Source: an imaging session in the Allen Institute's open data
# A mouse quits its task, and each picture sets the activity level of inhibitory neurons in its visual cortex

Five minutes into an hour-long visual task, this mouse stopped working and began to run. It covered about 520 metres while the pictures kept flashing, and it answered none of the remaining 328 picture changes. That left a long, steady period in which 603 inhibitory neurons of its primary visual cortex could be watched with no rewards and almost no licking.

Their combined activity swung up and down over tens of seconds, in a way that looked like drifting arousal. About half of the swing came from something else: which picture was being repeated. One picture held the inhibitory population high and another held it low, at every depth and even during the blank gaps between flashes. Two groups of cells that took turns within each flash cycle largely rose and fell together on this slower scale.

## The circuit and the experiment

Cortical inhibitory neurons come in several families, known from other work. Parvalbumin (PV) cells pool input from nearby excitatory neurons and inhibit them in return. Somatostatin (SST) cells mainly inhibit dendrites and favour large, strong stimuli. VIP cells inhibit SST cells, are inhibited by them, and are active during running. Layer 1, at the surface, holds further types.

This adult male mouse carried the calcium indicator jGCaMP8s in inhibitory neurons of all families, so the recording cannot say which family a cell belongs to. A two-photon microscope imaged eight planes, 38 to 327 micrometres deep and 400 micrometres across, about 9.5 times a second. Activity is given as fluorescence in percent above each cell's baseline, and differences as points on that scale.

The mouse was at a late stage of training in change detection. One of eight natural pictures, presumably familiar by now, appeared for 250 milliseconds, followed by 500 milliseconds of grey. The picture repeated, typically about a dozen times, and then changed. A prompt lick after a change earned a reward. Five minutes of grey screen came before and after the task, and ten showings of a 30-second film closed the session.

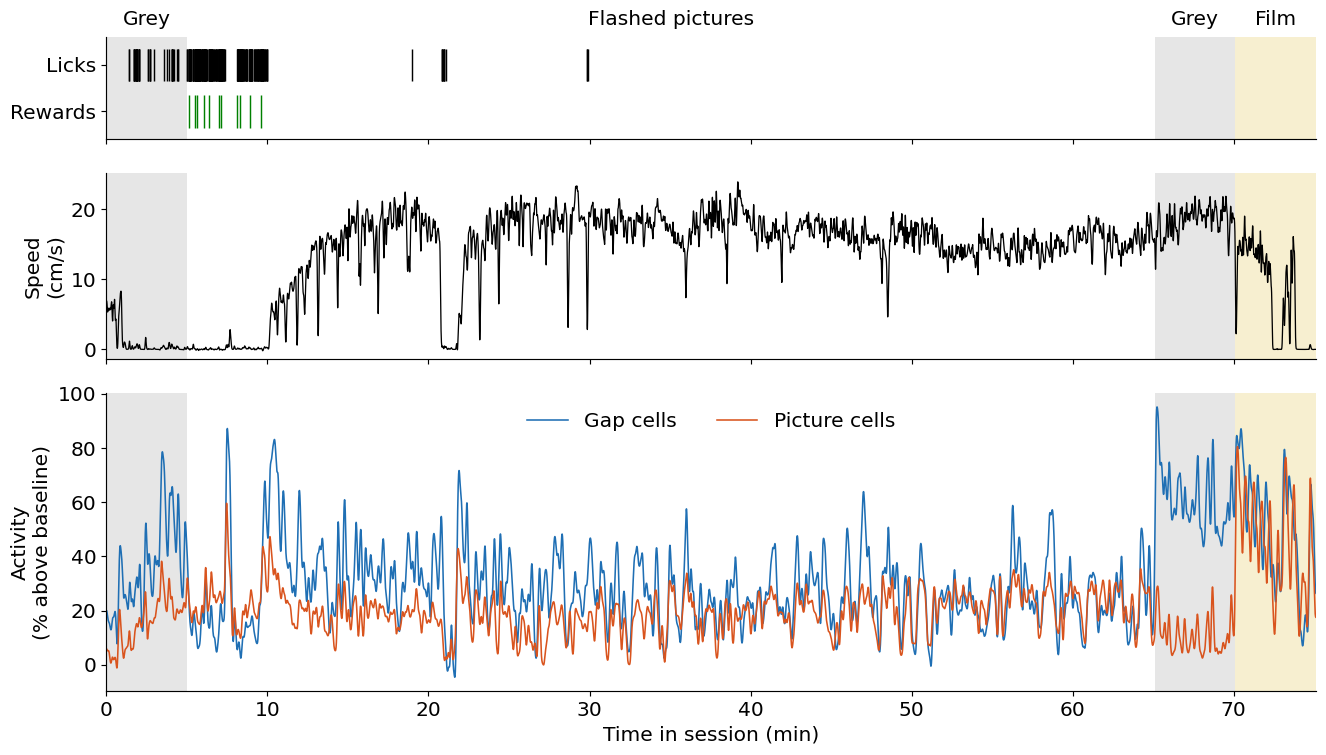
At first the mouse stood still, collected five free rewards and caught six of nine further changes. For the remaining 55 minutes it licked only 12 times and ran 97% of the time, at a median of 16 centimetres per second. Why it quit is unknown. The findings come from this running period unless stated otherwise.

## 1. Two groups take turns, and shallow cells favour the gaps

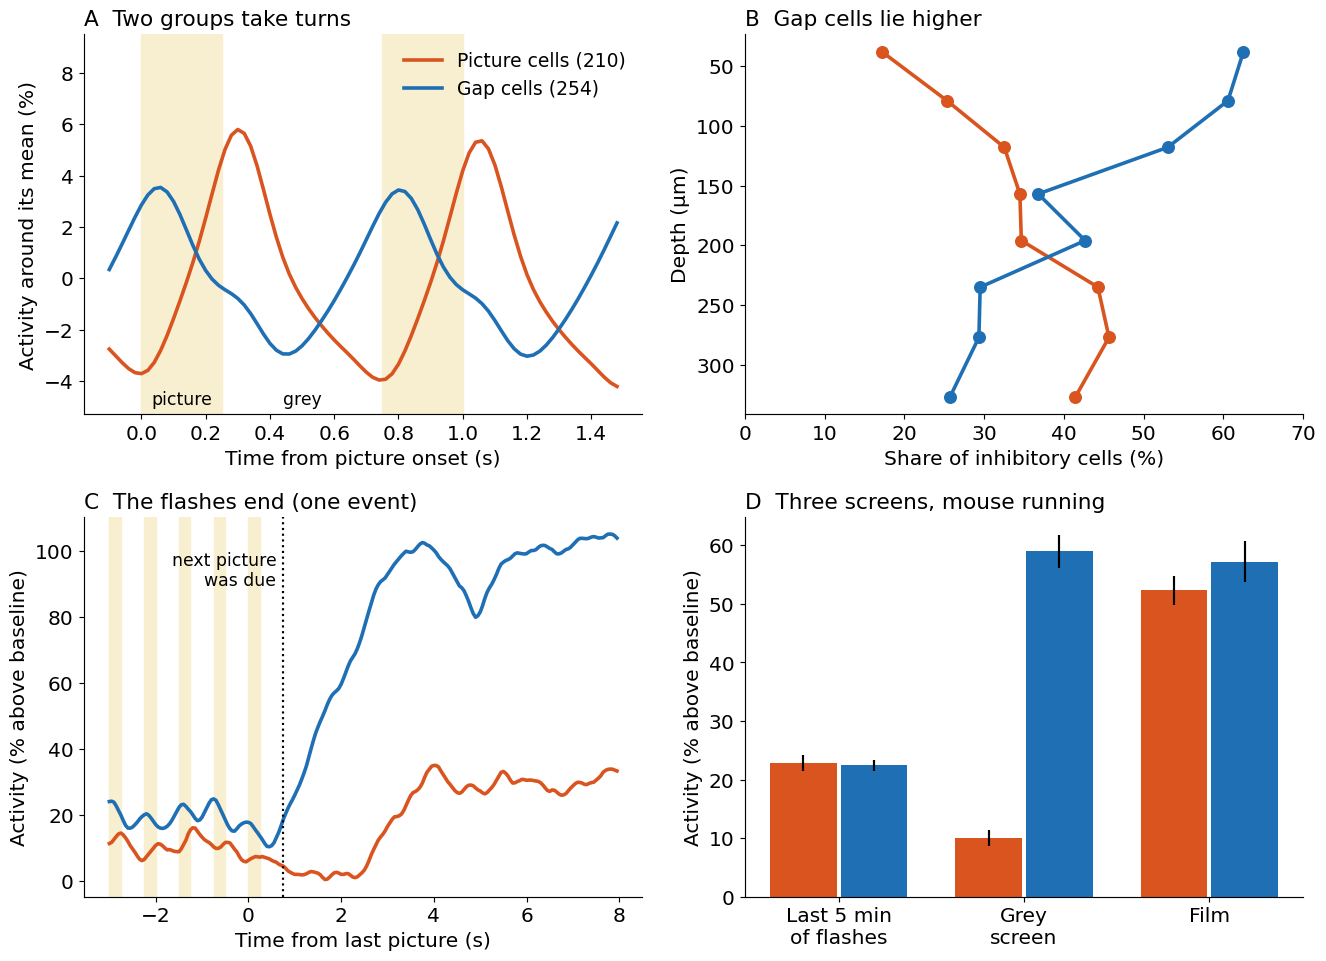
Of the 603 cells, 210 (35%) rose during each picture and peaked about 0.3 seconds after its onset. I call them picture cells. Another 254 (42%) fell during the picture, and 245 of these climbed again through the grey interval until the next picture cut them off. I call them gap cells. The rest showed no consistent direction across pictures. With flash times scrambled, only three cells qualified for either group.

Gap cells made up 58% of the cells in the top three planes and 28% in the bottom three. Picture cells went the other way, from 26% to 44%. The mouse's speed itself rippled with each flash, by about 1 centimetre per second, but the alternation did not need running. While the mouse stood and worked, 95% of picture cells and 79% of gap cells already moved in the same direction, although the climb in the gap was about half as large. Nor was it borrowed from the neuropil, the mesh of labelled axons and dendrites around the cell bodies. The neuropil brightened with each picture, yet 77% of gap cells dimmed even before its light was subtracted.

This much is expected. VIP cells ramp up between familiar pictures and are suppressed by their onset (Garrett et al., 2020, PMC7043888), and a smaller inhibitory family, called Sncg, is also suppressed by visual stimuli (Bugeon et al., 2022, PMC9279161). Gap cells probably include both, along with layer 1 types. Picture cells are probably rich in PV and SST cells.

## 2. The flashes hold gap cells down, and a grey screen releases them

After the last picture of the task, the gap cells kept climbing past the moment when the next one was due. They went from 19% at that moment to 93% three seconds after the last onset. This happened only once, and after the picture that held them lowest, but the rise exceeded any equally long rise in the running period. It began before the mouse briefly braked, although surprise may have added to its peak. Picture cells followed only about two seconds later.

The gap cells then stayed high. They averaged 59% on the grey screen, against 22% in the last five minutes of flashes, and were still at 54% in the fifth minute. Picture cells settled lower, from 23% to 10%. The mouse ran a little faster on grey, 19 against 16 centimetres per second, but gap cells also preferred grey at the start of the session, when it was standing (40%, against 22% in the first five minutes of flashes).

Activity that lasts five minutes is unlikely to be anticipation of the next flash. More probably the gap cells are active by default, each picture knocks them down, and their ramp is the start of a recovery that half a second never lets them finish.

The film complicates this. VIP cells are known to be suppressed by high-contrast gratings (Millman et al., 2020, PMC7591255), so continuous natural scenes might have quietened the gap cells. Instead both groups were high while the mouse ran through the early showings, gap cells at 57% and picture cells at 52%. The film was a real visual drive, since 96% of all cells followed it more repeatably than chance. But gap cells sank from 83% in the first showing to 52% in the fourth, and averaged 30% when the mouse later stood still. Even under flashes they reached 75 to 80% when the mouse broke off licking or first began to run. Arousal may therefore have masked suppression by the film. Alternatively, suppression may need abrupt onsets or familiar pictures.

## 3. Each picture sets a level for most of the population

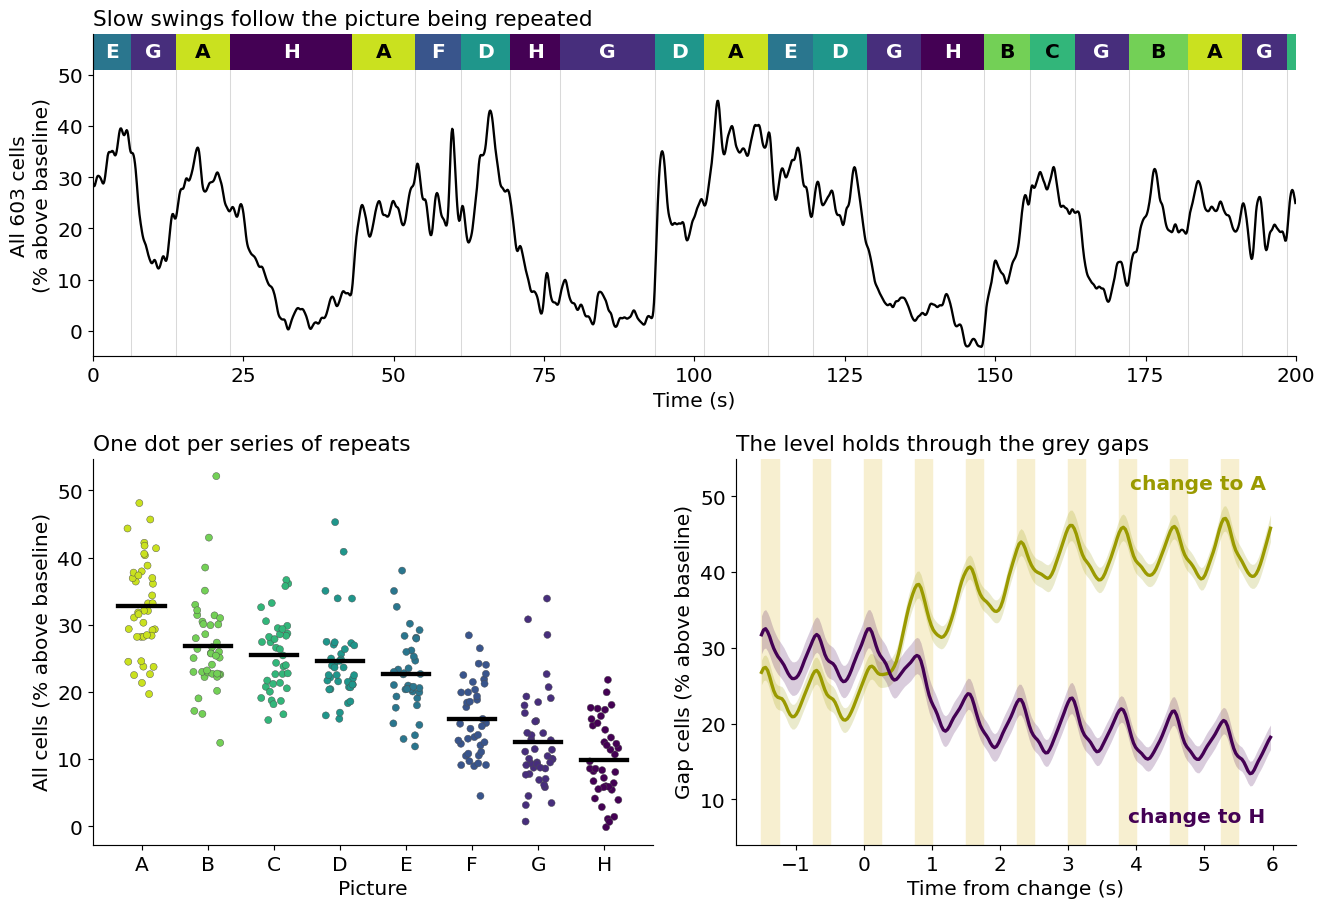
The pictures are lettered here from A to H by the activity they sustained. From the fifth flash of a series onwards, the population averaged 33% during A and 10% during H. Firing inferred from the calcium signal differed about 2.5-fold. In all, 439 cells (73%) were reliably more active during A than during H, and only 34 (6%) did the reverse.

Picture identity accounted for 58% of the variation in population activity among 313 series of repeats, against at most 8% when the picture sequence was shifted in time. The profile across the eight pictures was nearly the same in the two halves of the running period (correlation 0.96), at all eight depths (at least 0.97) and in the four quarters of the imaged field (at least 0.94). Its size shrank with depth: A and H differed by about 28 points in the top three planes and by 11 in the deepest.

Running does not explain it. Mean speed lay between 16.1 and 17.0 centimetres per second for all eight pictures. From flash to flash, the recent pictures predicted 45% of the variation in held-out population activity, and speed predicted 4%. The neuropil shared the effect, as inhibitory processes should, but 83% of cells still favoured A over H when its light was subtracted in full.

The surprise is that the two groups agreed on the extremes. If picture cells simply inhibited gap cells, a picture that drove the first group hard would push the second group lowest. Yet gap cells averaged 44% under A and 16% under H, and picture cells 23% and 6%. Picture H held gap cells far below their grey-screen level while leaving the average picture cell about as quiet as a blank screen did. The agreement was looser among pictures A to E, which all held picture cells at 22 to 25% while gap cells ranged from 25 to 44%. Picture A was the favourite of 60% of gap cells, although the brief response it evoked in picture cells ranked only fifth of eight.

A common supply of excitation is the likeliest cause. PV cells, for example, are broadly tuned and receive strong input from their excitatory neighbours (Znamenskiy et al., 2024, PMC7618320). My guess is that some pictures sustain the excitatory network in this patch of cortex while others suppress it, perhaps through the surrounding parts of the scene, and that most inhibitory cells inherit the result. The pictures were matched in overall brightness, but their local brightness and contrast were not available to test this, nor were their effects on pupil and gaze. A patch viewing another part of the screen might rank them quite differently.

## 4. The level bridges the gap but is not a long memory

The difference between pictures did not fade while the screen was grey. At the very end of the gap, the population stood at 33% after A and 10% after H, the same as its average over the whole cycle. Stray light from the screen cannot cause this, because the screen was then identical.

Lingering calcium explains part of it, but probably not all. The gap cells' inferred firing late in the gap was 2.4 times greater after A than after H, and roughly followed the ranking of the pictures in between. Their climb during the grey also depended on the picture, though not in rank order: it was 6.5 points after A, 5.1 after H and smaller still after pictures B to E. The pattern of climbs across gap cells in a single interval identified the preceding picture 55% of the time in held-out data, where chance is 12.5%.

It is tempting to go further, because the cell bodies needed about four flashes to cover 90% of the way to a new picture's level, as if the circuit were accumulating evidence. The faster signals argue against this. The neuropil had covered 97% of the way by the second flash and kept only 7% of the previous picture's influence. Inferred firing switched within the first cycle. The slow build-up is most probably calcium accumulating in cell bodies.

The circuit thus seems to carry a picture-specific state across half a second and to replace it when the next picture differs. Responses to the picture's disappearance, or a recovery from suppression that depends on the picture, could do this without any dedicated memory mechanism.

## 5. Cells keep signalling changes that the mouse no longer reports

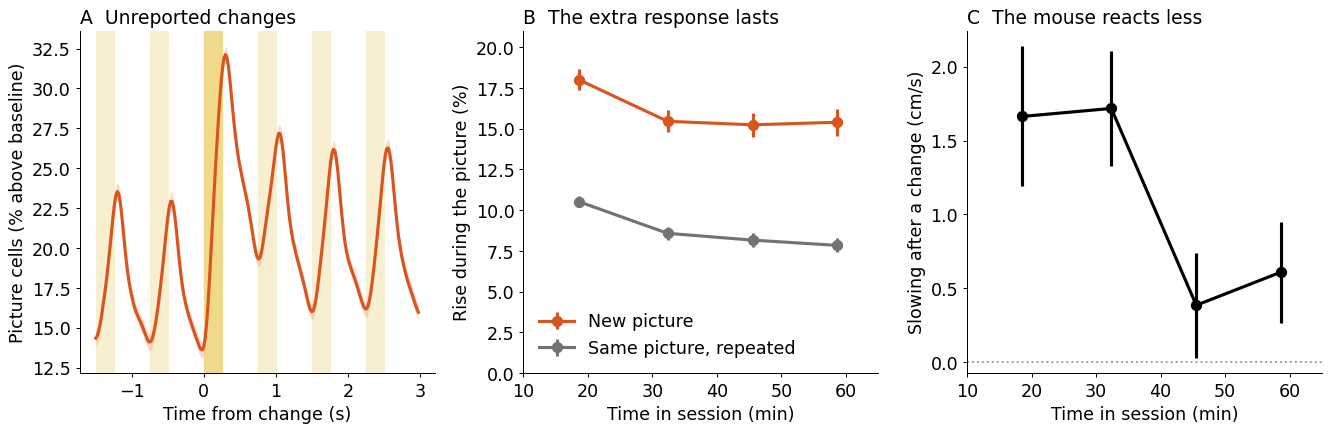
Across 310 unanswered changes, picture cells rose by 16.0 points to the new picture and by 8.8 points to its fifth to seventh showings. The response to the change was reliably larger in 140 of the 210 cells and smaller in two. Most of the excess was gone by the second flash. Gap cells dipped less than usual at a change, by 2.3 instead of 4.1 points. The whole population distinguished a single change from a repeat of the same picture with 93% accuracy in held-out trials.

The mouse had not become blind to the changes. It slowed by 1.1 centimetres per second on average after them, and not after ordinary repeats or sham changes. This trace of a reaction faded, from 1.7 centimetres per second in the first half of the running period to 0.5 in the second. The picture cells' extra response did not fade: it measured 7.5, 6.9, 7.1 and 7.6 points in successive quarters. It was the same size whether or not the mouse slowed.

Adaptation to the repeated picture would produce such an automatic signal, and models with depressing synapses reproduce cortical activity in this task (Hu et al., 2021, PMC8480767). Whatever failed in this mouse probably lay beyond the detection of change in primary visual cortex.

Whether engagement enlarges the signal remains open. The excess was 14 points for the 14 changes in the first five minutes, which also came with standing still, licking and reward. But it ranged from 3 to 15 points depending on the new picture, and the same mix of pictures gave about 10 during running. With so few changes, the remaining difference could be chance.

## 6. Without a stimulus, the population surges on its own

On the final grey screen the mouse ran steadily, yet the population surged 13 times in under five minutes, for about five seconds each time. One shared fluctuation carried 24% of the cells' variance, against 3% when their traces were shifted apart in time, and 88% of cells moved with it. It was unrelated to speed (correlation −0.05).

A few isolated changes of state moved the population far more than variations in speed did. During the mouse's one long pause, 21 minutes into the session, population activity fell from 21% to 4%. As the mouse set off again, at only 3 centimetres per second, activity reached 50%. Back at full speed it was 20%. When the film began, the mouse halted and activity reached 83%, although the film's own drive contributed. Arousal signals such as acetylcholine are a plausible source, but no pupil measurement was available to check.

Spontaneous and evoked activity overlapped in part. Cells that joined the grey-screen surges also joined the shared fluctuations during the task that the pictures did not explain (correlation across cells 0.65). Cells that joined those task fluctuations also differed most between pictures A and H (0.58). But the direct link between grey-screen surges and the picture effect was weak (0.27), and the cells' participation on grey differed greatly between standing early and running late (0.18). Pictures and internal state seem to act on overlapping sets of cells, with weights that shift either with behaviour or over the hour.

A small minority ran against the crowd. Twenty-one cells fell when the rest rose during the task, and 17 of them were picture cells. As a group they dropped from 47% to 1% when the flashes ended, and 13 were more active under H than under A. They might be SST cells opposed to VIP cells, and might supply some of the suppression under H. This is a guess, and their opposition is partly uncertain, since only six showed it before neuropil light was subtracted.

## 7. Beneath the shared level, each cell keeps its own preferences

The common ranking did not make the cells interchangeable. It coexisted with individual preferences that lasted the session. Among 451 cells that distinguished the pictures in the first 15 minutes of steady running, the profile across pictures correlated at a median of 0.87 with the same cell's profile in the last 15 minutes. Samples interleaved in time gave 0.92, and profiles from different cells gave 0.43. With the shared ranking removed, the early-to-late correlation was still 0.75. Gap cells were as stable as picture cells.

There was a little drift. The single best picture stayed the same in 60% of these cells, against 71% expected from sampling noise alone. The gap cells' climb grew from 4.5 to 5.6 points over the running period, while the picture cells' rise to each repeat shrank by about a quarter. Their peaks did not fall, however. Instead their activity between flashes rose, from 13% to 20%. The imaged planes moved by less than 3 micrometres, so a slow change of state is a likelier cause than habituation or loss of focus.

None of this blurred the identity of the picture. Population patterns from the first 15 minutes of running identified essentially every repeated picture in the last 15. Patterns from the running period also identified 96% of repeated pictures in the opening minutes, when the mouse stood still and worked. Stable wiring from differently tuned excitatory neighbours is the probable basis.

## What this session suggests

In this one patch of one mouse's cortex, the activity of inhibitory neurons was organised on two timescales. Within each flash cycle, two intermingled groups alternated, one commoner near the surface and the other deeper down. Across cycles, both followed a level set by the picture, with internally generated surges added on top. Excitatory neurons were not recorded, so it remains open whether a high level means a more strongly inhibited cortex or, as I suspect, a more active one whose inhibition is keeping pace.

